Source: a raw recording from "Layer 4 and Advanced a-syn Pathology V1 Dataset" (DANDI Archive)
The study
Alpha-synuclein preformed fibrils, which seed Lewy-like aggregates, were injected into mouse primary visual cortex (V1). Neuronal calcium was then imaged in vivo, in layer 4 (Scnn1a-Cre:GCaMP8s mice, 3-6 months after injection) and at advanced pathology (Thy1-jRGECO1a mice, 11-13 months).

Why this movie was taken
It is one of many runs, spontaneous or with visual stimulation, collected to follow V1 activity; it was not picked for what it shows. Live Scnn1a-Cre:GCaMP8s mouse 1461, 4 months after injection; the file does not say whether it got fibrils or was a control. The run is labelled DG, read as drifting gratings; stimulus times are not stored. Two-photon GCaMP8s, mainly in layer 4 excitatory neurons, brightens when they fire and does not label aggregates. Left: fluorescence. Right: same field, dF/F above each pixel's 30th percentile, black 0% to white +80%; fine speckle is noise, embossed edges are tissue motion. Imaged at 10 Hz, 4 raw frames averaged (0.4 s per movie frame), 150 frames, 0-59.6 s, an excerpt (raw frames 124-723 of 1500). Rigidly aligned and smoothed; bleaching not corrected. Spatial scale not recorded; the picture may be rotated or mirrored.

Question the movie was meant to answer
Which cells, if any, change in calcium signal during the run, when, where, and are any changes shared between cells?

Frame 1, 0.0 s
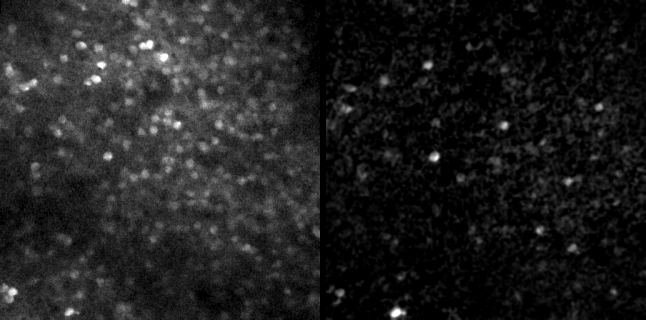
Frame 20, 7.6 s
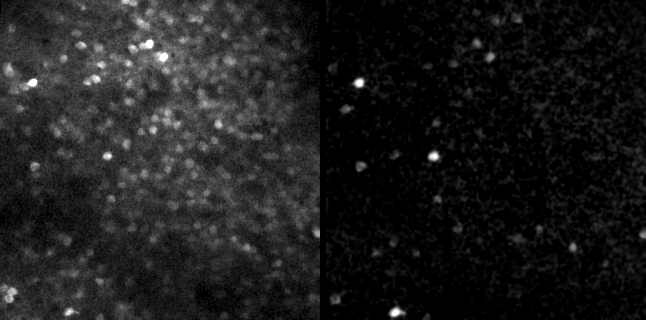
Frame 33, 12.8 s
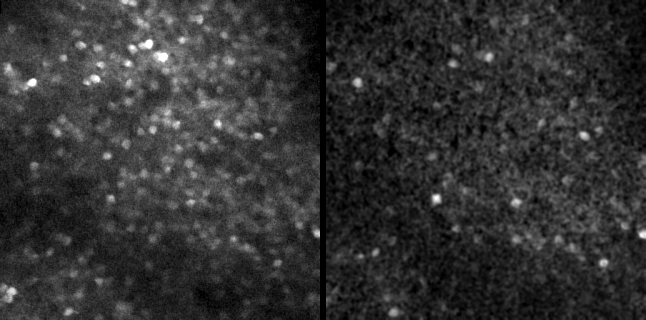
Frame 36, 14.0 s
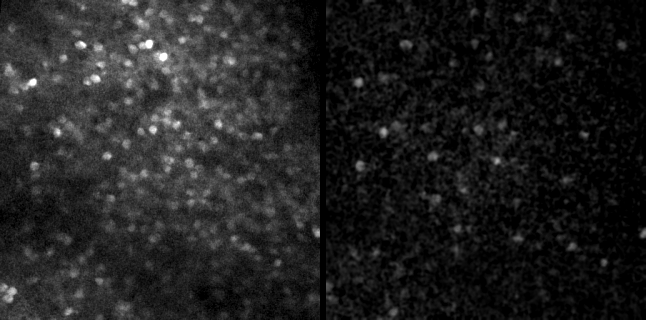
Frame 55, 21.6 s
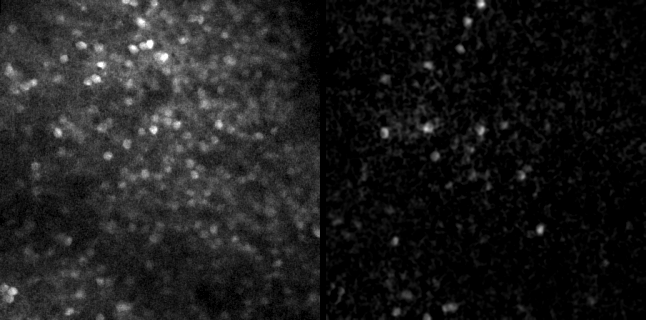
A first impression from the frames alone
A minority of layer 4 cells fire in single sustained epochs of about 8-12 s that outlast two or three 4 s beats. Seen: the left-of-centre cell is high in every sampled panel from 0.0 to 10.0 s and then nearly silent for the remaining 50 s. The top cell right of centre is high in the sampled panels from 37.2 to 46.4 s, holds through 42.4 s while others dip, and is then lost. Known: GCaMP8s decays far faster than this, so firing must be sustained or repeated. Inference: a grating-driven layer 4 cell should switch on and off with the stimulus. These cells seem to ride through both halves of the cycle, so they may follow a slower variable such as arousal, eye position, persistent recurrent excitation or hyperexcitability. The movie thus holds two time scales, and the 4 s clock does not explain the slower one. Slow calcium clearance in an unhealthy or over-expressing cell is an alternative.

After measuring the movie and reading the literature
Some visual neurons stay active for ten seconds
In this one-minute clip 13 of 117 active mouse visual cortex neurons stayed bright for 8 seconds or more across several 4-second population beats, and similar long episodes occur in recordings listed as having no visual stimulus, so they look like ordinary slow activity, though the cause was not measured.

Not tested, because the files lack them: firing, pupil, running, stimulus times and treatment. The cause below is therefore inferred.

Layer 4 of visual cortex receives the thalamic input, so under repeated gratings its cells might be expected to switch on and off with the stimulus. The reader saw a few that seemed not to. I measured somata with local background subtracted.

The observation largely holds: the three cells are high at 0-11.6, 3.2-15.2 and 36.0-48.8 s. Bright cells clip in the displayed fluorescence, but the dF/F panel and unclipped rim pixels show the same states, and surrounding texture stays stable. Two details were wrong: the upper-left cell is active several times, and the left-of-centre cell keeps a low tail to about 30 s; detrending shortens its run to 4.8 s. In all, 13 of 117 active cells have a run of 8 s or more, falling to 7 after detrending and 2 at a 70% threshold, so 'a minority' is a threshold-dependent tail.

The 4 s beat is real in four of four DG movies and missing in two of two spontaneous ones, so it is probably the stimulus cycle. The long plateaus fall only to 69-81% of maximum each cycle; a beat-following cell falls to 19%. The top cell keeps a ripple in phase with the population, so it rides on the beat rather than ignoring it.

Long runs do not need the beat: 54 of 213 cells in spontaneous movies and 40 of 396 in DG movies have them. I first took this as an excess in spontaneous activity. It is not robust: it weakens at higher thresholds and vanishes when 4 s smoothing removes the beat (49.3 vs 44.7%, P 0.31). The simpler reading is a similar slow component in both, interrupted by the beat in DG runs. Runs exceed 4 s block shuffling here, yet not phase-randomised traces with the same spectrum.

Slow clearance is a partial rival: these cells are bright, and some decay slowly. But from each cell's steepest fall, one impulse would stay above half for at most 2.9 s in 13 of 13, so drive must be sustained or repeated, if clearance is linear. Successive similar gratings cannot be excluded.

The nearest opened work is infraslow single-neuron firing in mouse frontal cortex and pupil-linked firing in thalamus. What is left as new is only the setting. Nothing ties it to fibrils: no paper for the dataset was found, and a related fibril study found unchanged transient kinetics. The 1500-frame recording with stimulus and behaviour would settle it.

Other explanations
1. Slow clearance or over-expression in bright cells, 15% as main cause. For: UL, LC, TOP are at the 98th, 93rd, 92nd percentile of baseline brightness; brightness correlates with run length here (rho 0.19, P 0.043), in 1095 (0.29) and 1271 (0.33), though brighter cells also give cleaner traces; TOP half-decay 3.2 s and several others 2.4-6.8 s vs cell median 0.8 s. Against: five of 13 long-run cells decay to half within 0.8 s; taking each cell's steepest fall as its clearance, one impulse would stay above half for only 0.6-2.9 s in all 13 (LC 2.0, UL 1.3, TOP 1.9), so sustained or repeated drive is needed if clearance is linear and constant; no correlation with brightness in spontaneous runs (P 0.18, 0.63) and a reversed one in 1159 (rho -0.28). Linear clearance is an assumption.
2. Responses to successive similar gratings (directions stepped in order), 10%. For: TOP's ripple is in phase with the beat. Against: long runs without the beat; no consistent return lag. Direction order is not stored.
3. Focus drift, motion or bleaching, 5%. Against: stable texture, cell-specific timing. For: LC drops to 4.8 s and the count from 13 to 7 of 117 on detrending; sharpness loss at 26-30 s.
4. Fibril hyperexcitability: untestable, treatment unknown; not needed.

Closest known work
Nearest: PMC6458908 (selected passages opened): 1/f spectra and cell-specific infraslow (0.01-1 Hz) firing-rate changes linked to arousal in mouse prefrontal cortex, citing V1 work. Same: single neurons vary over seconds to tens of seconds apart from fast population activity. Differs: spikes, frontal cortex, no fibrils or gratings. Left as new: only that similar slow states are seen in layer 4 GCaMP8s signals with a 4 s beat superimposed.
PMC11093384 (passages opened): mouse visual thalamus firing coupled to pupil from seconds to minutes. Same: slow state signal upstream of layer 4. Differs: thalamus, spikes, pupil measured.
PMC5766587 (passages opened): tens-of-seconds firing variation in isolated cortex slices. Differs: in vitro, S1.
PMC8643497 (passages opened): striatal fibrils raise layer 2/3 S1 activity; transient kinetics unchanged. Same: fibril model, two-photon. Differs: layer, area, GCaMP6s; cites a transgenic synuclein model with slower decay.
PMC9699699 (passages opened): long or high GCaMP expression gives wider, occasionally ultralong calcium events in cultured neurons; supports rival 1 as possible. Differs: GCaMP6m/7b virus, culture.
PMC6971207 (passages opened): layer 4 Scnn1a GCaMP6f imaging under gratings; passages seen do not report epoch length.

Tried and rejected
- My own earlier reading that long runs are commoner without a stimulus: narrowed. It holds at half height but weakens at 60-70% and disappears after 4 s smoothing.
- Clipping as cause of plateaus: rejected by dF/F panel and unclipped pixels.
- Shared z-drift as main cause: not supported by texture, shifts or neighbours; detrending still removes about half the count.
- Chance run of independent beats: rejected in the main movie (0.111 vs 97.5th percentile 0.051), but drift would also beat this null; in DG 1159 it is not rejected (0.015 vs 0.015).
- Distinct state beyond the slow spectrum: surrogates give more, not fewer, runs.
- Long-run cells as a class blind to the beat: not shown; 3/13 have a strong 0.25 Hz peak vs 46/104 others, medians 5.2 vs 6.6.
- A single slowly cleared impulse: rejected for 13/13 under linear constant clearance.
- Ordered-direction return at 16 or 32 s: weak bump in the main movie only.
- Matching cells between 1461 movies: image correlation 0.115, no usable match.
- Projection, averaging, excerpting: 0.4 s averaging cannot merge beats 4 s apart (others show them) but hides sub-0.4 s structure; the 60 s excerpt truncates LC's onset and prevents testing recurrence; the 30th-percentile baseline sets the display's zero but I used the fluorescence panel. 8-bit display data, rigid alignment only.

